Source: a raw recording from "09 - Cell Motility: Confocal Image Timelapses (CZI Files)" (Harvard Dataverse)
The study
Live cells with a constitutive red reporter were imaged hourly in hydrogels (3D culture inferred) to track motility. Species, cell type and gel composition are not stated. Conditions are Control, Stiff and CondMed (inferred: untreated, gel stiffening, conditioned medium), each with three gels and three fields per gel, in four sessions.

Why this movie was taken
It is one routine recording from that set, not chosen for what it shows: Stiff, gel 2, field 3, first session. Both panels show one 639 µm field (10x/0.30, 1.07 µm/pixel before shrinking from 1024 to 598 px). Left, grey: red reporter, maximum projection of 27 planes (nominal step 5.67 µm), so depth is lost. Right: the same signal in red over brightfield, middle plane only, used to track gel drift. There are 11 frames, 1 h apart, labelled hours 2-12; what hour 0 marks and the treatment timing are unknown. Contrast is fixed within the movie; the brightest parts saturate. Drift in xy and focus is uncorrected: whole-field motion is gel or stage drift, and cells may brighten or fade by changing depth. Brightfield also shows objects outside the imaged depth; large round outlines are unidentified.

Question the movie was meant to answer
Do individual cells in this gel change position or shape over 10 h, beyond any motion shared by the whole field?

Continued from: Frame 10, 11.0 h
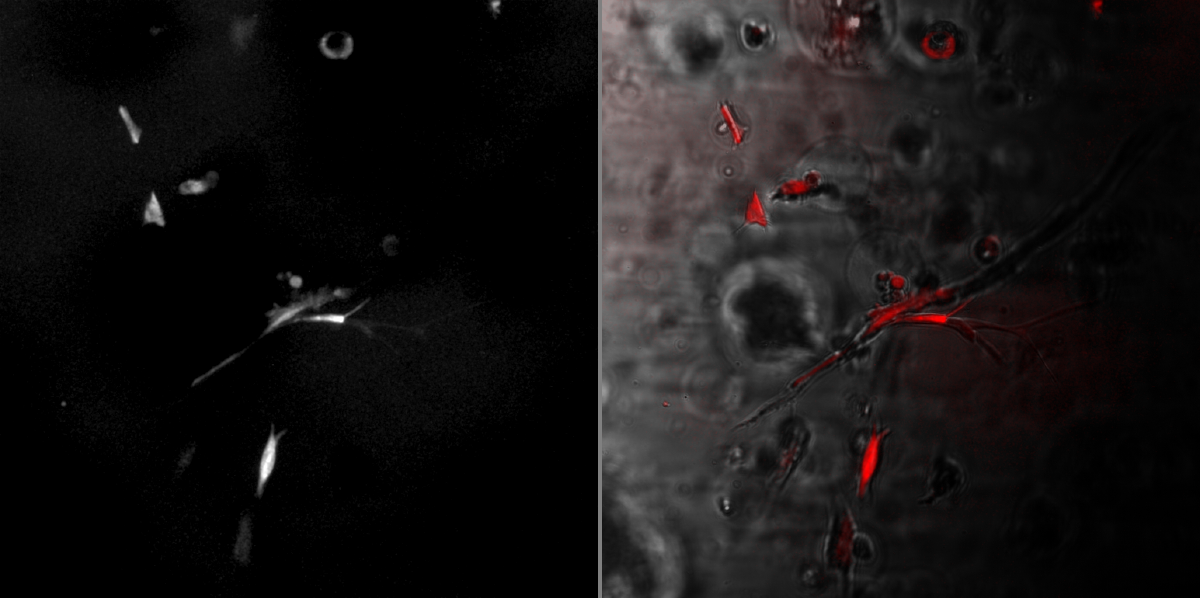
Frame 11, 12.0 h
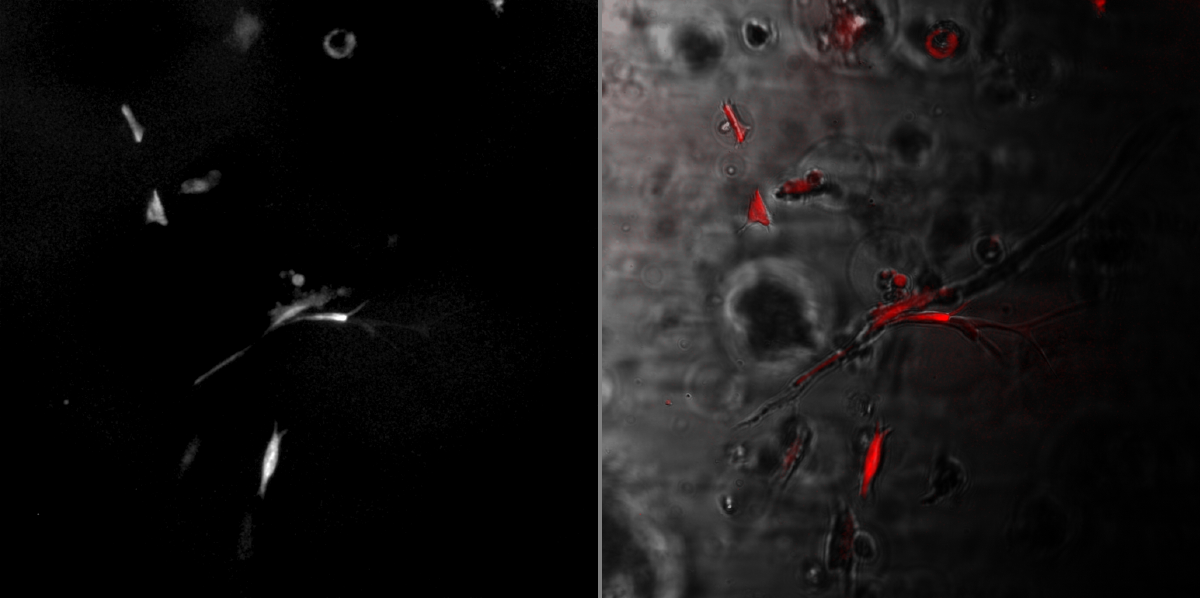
The cells stay anchored within a shared drift of about 3 µm, and the reporter losses now look more like cells leaving the imaged depth than like cells dying. The round cell beside the elongated pair fades to a trace while its brightfield outline remains, as a dying cell with a leaky membrane could. But the clustered cell also drops by about a third and the bottom cell nearly disappears, while a blurred cell near the top brightens. The round cell's brightfield image has also gained a bright central spot since about 8 h, as a sphere going out of focus would. Death of this one cell remains possible, since its outline is still fairly clear.

The bright neighbour's upper branch appears 5-6 µm shorter than at 11 h, so its long reach has probably been withdrawn. Its signal is also weaker, as it is a little in most cells this hour, so part of the tip may be hidden. The thick cell's reporter ends still sooner along its strand. The wedge keeps its apex and arched base, with thin brightfield processes at its lower corners.

Over the ten hours, no tracked body clearly migrates; the wedge's corner and that branch are the best evidence for active reshaping. Anchorage without net traction or confinement by the mesh could both explain this, and the movie cannot separate them.

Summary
Cells in a 3D matrix generally move by extending actin-driven protrusions, gripping, and contracting (PMC6980736), provided the mesh yields or offers a path. Here, protrusions and edges changed while bodies stayed anchored. From 2 to 12 h, cells, debris and unlabelled outlines shifted together by nearly 50 µm, with early hours reaching about 10 µm and later ones usually 2-4 µm, as in a gel or stage that is settling. The wedge-shaped cell lost a corner spike at 4 h, drew in that corner at 5 h and pushed it out again at 7 h. It then kept an arched base between pointed corners, probably held taut by contractile cortex; similar arcs form in cells in collagen gels (PMC8391736). The bright cell of the elongated pair lengthened a short branch at 5, 8 and 11 h, but it had shortened again by 7 and 12 h, and the body never followed. Reporter along its thick neighbour ended steadily sooner from 5 h on, along a strand still visible in brightfield. Several compact cells, the bottom cell and the clustered cell dimmed in turn, while the ring-shaped cell near the top and the spindle below the pair brightened, so depth drift contributes throughout. Everything is also slightly dimmer at 10 and 12 h, in other fields of the session too, so small losses in those hours mean little.

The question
The movie answers this partly. For position, the answer is fairly clear: no tracked body shows convincing migration. The wedge, upper spindle, clustered cell and elongated pair keep nearly the same spacing throughout. Residual differences of several micrometres are no larger than those between neighbouring patches of the brightfield background, so they may reflect uneven gel motion. Movement along the depth axis cannot be assessed. For shape, a few cells change modestly. The wedge's corner at 4-7 h and the bright cell's branch, which moves out and back by about 4-8 µm, are the best evidence, though rotation or refocusing could contribute. One field cannot show whether stiffening caused the immobility.

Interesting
First, cells lose reporter one after another: the small round cell beyond the spindle by 9-10 h, the compact cell near the top by 11 h and the round cell beside the pair by 12 h, all keeping brightfield outlines. Membrane leakage and death could do this, but depth drift fits better: others brighten meanwhile, brightfield focus changes steadily, and round cells in two other stiff fields kept their reporter. Confidence in depth drift is moderate, because some outlines stay clear. A viability dye and a deeper stack would separate these.

Second, the thick cell's reporter ends about 50-65 µm sooner at 12 h than at 2-3 h, while the strand persists and its opposite tail grows brighter, up to a fixed end. The cell may be shifting cytoplasm toward that tail, or tilting through the imaged depth. Confidence in real movement is low. A membrane label, a labelled gel and photobleaching recovery would test this.

Third, the wedge narrows by about 3 µm and its apex advances by about 5 µm, mostly by 9 h and without its body leaving. It may be slowly polarising in place. Confidence is low to moderate, because slow rotation could do the same. The spindle below the pair seems to lengthen too, but its reporter only fills a second prong and a lower strand that brightfield traced from the start. Volumetric imaging with gel beads and an actin reporter, with and without actin or myosin inhibition, would test this.

